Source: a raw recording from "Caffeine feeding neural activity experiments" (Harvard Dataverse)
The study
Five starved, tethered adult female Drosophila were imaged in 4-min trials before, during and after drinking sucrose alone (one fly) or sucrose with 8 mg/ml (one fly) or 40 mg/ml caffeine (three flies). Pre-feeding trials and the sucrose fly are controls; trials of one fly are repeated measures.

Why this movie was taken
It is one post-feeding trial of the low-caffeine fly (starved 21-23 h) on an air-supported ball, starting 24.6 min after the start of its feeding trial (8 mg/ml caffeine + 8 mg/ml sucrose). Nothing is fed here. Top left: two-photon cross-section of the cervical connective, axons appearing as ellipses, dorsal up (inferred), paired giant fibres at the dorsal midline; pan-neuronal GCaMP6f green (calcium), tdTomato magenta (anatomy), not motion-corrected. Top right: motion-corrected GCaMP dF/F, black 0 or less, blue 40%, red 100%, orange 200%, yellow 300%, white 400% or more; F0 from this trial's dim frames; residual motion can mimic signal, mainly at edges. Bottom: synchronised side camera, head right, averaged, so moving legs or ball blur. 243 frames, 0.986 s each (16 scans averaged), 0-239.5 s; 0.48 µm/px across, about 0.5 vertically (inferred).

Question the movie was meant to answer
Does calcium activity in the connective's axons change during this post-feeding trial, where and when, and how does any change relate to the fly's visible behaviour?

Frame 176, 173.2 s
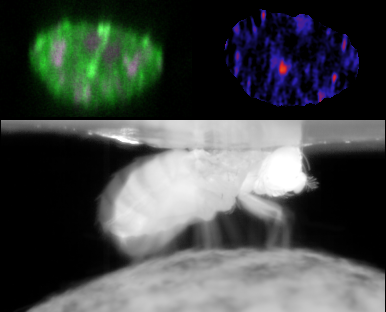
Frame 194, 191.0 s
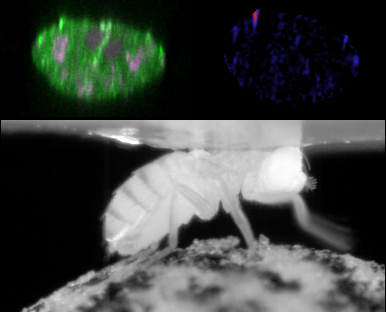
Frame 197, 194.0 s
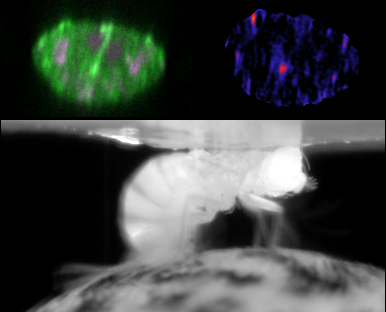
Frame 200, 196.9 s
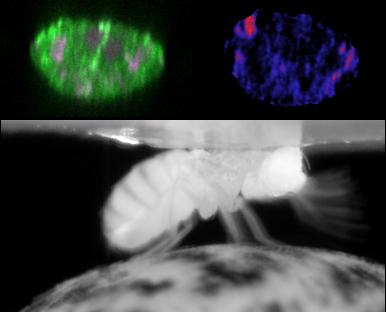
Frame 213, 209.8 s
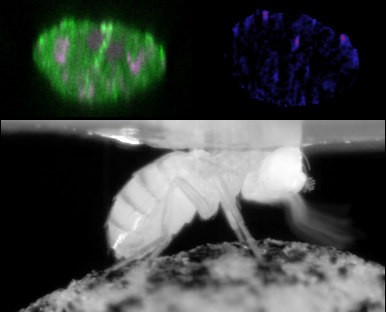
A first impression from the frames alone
A compact central axon group follows combined leg and trunk movement, but not ball speed, held posture or stepping alone. In the frames, one compact GCaMP patch at the ventral end of the bright strip between the giant fibres switches within about one frame. It is strong during moving curls (173.2, 177.2, 184.1, 204.9 s) and during abdominal lifts or swings with little curl (76.2, 103.9, 112.8, 218.7 s). It is absent during fast ball motion with the abdomen stretched (179.1 s) and after stopping partly curled (207.8 s). The notes record GCaMP there about doubling while tdTomato rises at most about 10%, which favours calcium. Descending and ascending neurons are both known to share the connective. It is inference that these axons carry a coordination signal, for example trunk adjustment during leg work, hind-leg grooming or substrate probing. The same fly's unfed trial shows the group too, so it does not need caffeine. The selectivity for a combination of movements is the part not explained by a simple moving/resting switch.

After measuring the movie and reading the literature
A central neck-fibre spot marks some movements
In three recordings of one fly, a small spot of nerve fibres near the middle of the neck connective lights up during some bouts of leg movement and not others, and the pose of the front legs under the head tells the two apart better than the abdomen does.

Fibres between a fly's brain and nerve cord carry commands down and reports up. In one fly, a spot of about 4 by 6 um just below the giant fibres switches on and off within about a second. It is most likely calcium: after registration green roughly doubles while red rises 8-10%, and the ratio follows the displayed dF/F. It is present in all three trials of this fly, including the unfed one, and not evident in two other flies whose planes may differ.

What could not be tested comes first. Ball velocity, joint angles and cell identity are not in these files, and only one fly shows the spot. The one-second averaging blurs steps, makes ball speed a saturating measure, and could merge two behaviours into one frame or two neighbouring axons into one spot; it cannot itself make a compact green rise with little red change. Slow tissue shifts remain correlated with the spot, so a small out-of-plane share is possible.

The spot is never strongly on in 264 ball-still frames. In 349 moving frames it is strongly on in 130 and low in 107. In the main trial ball blur and mean connective activity are the same on and off; at 35 min the connective as a whole is also higher when the spot is on.

The first reader's rule, legs plus trunk, is partly right. With the abdomen uncurled, the spot follows abdomen blur in two of three trials (r=0.60, 0.59), and is on with a still abdomen in only 4 of 167 such frames. But overall it is on in 66 of 175 moving frames with little abdomen blur, off in 29 of 174 with much, and unrelated in the unfed trial. With the abdomen held curled and legs working it may be on or off.

The image region under the head predicts the spot in held-out trials better than the abdomen in three of three (r=0.61, 0.69, 0.80 against 0.55, 0.42, 0.23); adding the abdomen helps clearly in one. Averaged on-frames show front femora flexed under the head; off-frames often show them reaching forward. A hand-drawn femur box was not consistent, so pose, not a measured angle, is what is shown.

I infer, at about 45%, a locomotor-mode axon. Large ball shifts favour walking forward or turning one way when the spot is on, but this disappears when small shifts are included (p=0.28) and has few off pairs at large thresholds.

Walk, turn and state axons are well known in this preparation, nearest in PMC9605690; the source passages do not report this one. Full-rate treadmill and leg data would decide whether posture adds to velocity.

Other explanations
1) Front-leg posture or front-leg/proboscis motor state itself: about 25%. For: best predictor in 3 of 3 trials. Against: hand-placed femur box is inconsistent (moving r 0.51, 0.67, 0.07); scattered light can help an image predictor (thorax/holder brightness also predicts the patch, moving r 0.34-0.81).
2) First reader's leg-plus-trunk combination: about 17%. For: uncurled moving frames r=0.60 and 0.59; abdomen image predicts in every trial; abdomen was the best set within the 35-min trial (0.51). Against: 66 of 175 low-abdomen-blur moving frames on, 29 of 174 high-blur frames off, no positive relation in the unfed trial.
3) Plain moving/resting switch: about 5%. For: 0 of 264 still frames strongly on; ball blur alone r about -0.90 unfed. Against: 107 of 349 moving frames low, and ball blur has almost no relation within moving frames in 2 of 3 trials (r -0.09, -0.16; 0.41 unfed).
4) Motion or focus artefact: about 4%. For: patch correlates with lateral image shift (r 0.66-0.85) and red (r 0.61-0.74); the surrounding ring also correlates (all frames r 0.72-0.85). Against: green rises 74-125% versus red 6-10%; ring changes little in moving frames (0.21 vs 0.18, 0.35 vs 0.29, 0.18 vs 0.10). Out-of-plane movement of a red-poor axon is not fully excluded.
5) Moonwalker (backward) descending or six-leg-push ascending axons: about 4%. For: flexed legs. Against: large shifts go toward the abdomen, by the same weak test.

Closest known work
Nearest: PMC9605690 (Aymanns 2022, passages opened). Same: thoracic connective cross-section, many axons, behaving tethered flies; most descending axons encode walking, subsets encode turning or speed; walk axons also encode posterior movements. Differs: brain-only expression, real kinematics; backward walking not analysed. Left as new: only that one unidentified midline spot in one fly splits moving bouts by front-leg/trunk pose.
PMC6197219 (Chen 2018, opened): named axons for backward walking, six-leg push, and forward walking plus turning; genetic identity known there.
PMC10076225 (Chen 2023, passages opened): ascending axons encode behavioural states, generally not joint angles; one line encodes front-leg movement.
PMC12778575 (passages opened): steering descending neurons evoke particular leg gestures; different method.
PMC7710706 (passages opened): backward-walking circuits; nothing comparable in passages read.

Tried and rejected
Raw fixed-pixel red/green: dominated by tissue movement; replaced by registration (first attempt failed). Streak orientation: same on and off, no sign. Hand-placed femur/proboscis boxes: inconsistent. First texture-shift pass: no null, no clear sign; later passes depend on threshold. Earlier claim that ring and giant fibres do not follow the patch: withdrawn; the ring correlates, and giant fibres were not measured. Earlier claim that moving curls with the patch off refute the combination: narrowed, because most of those frames have low abdomen blur.

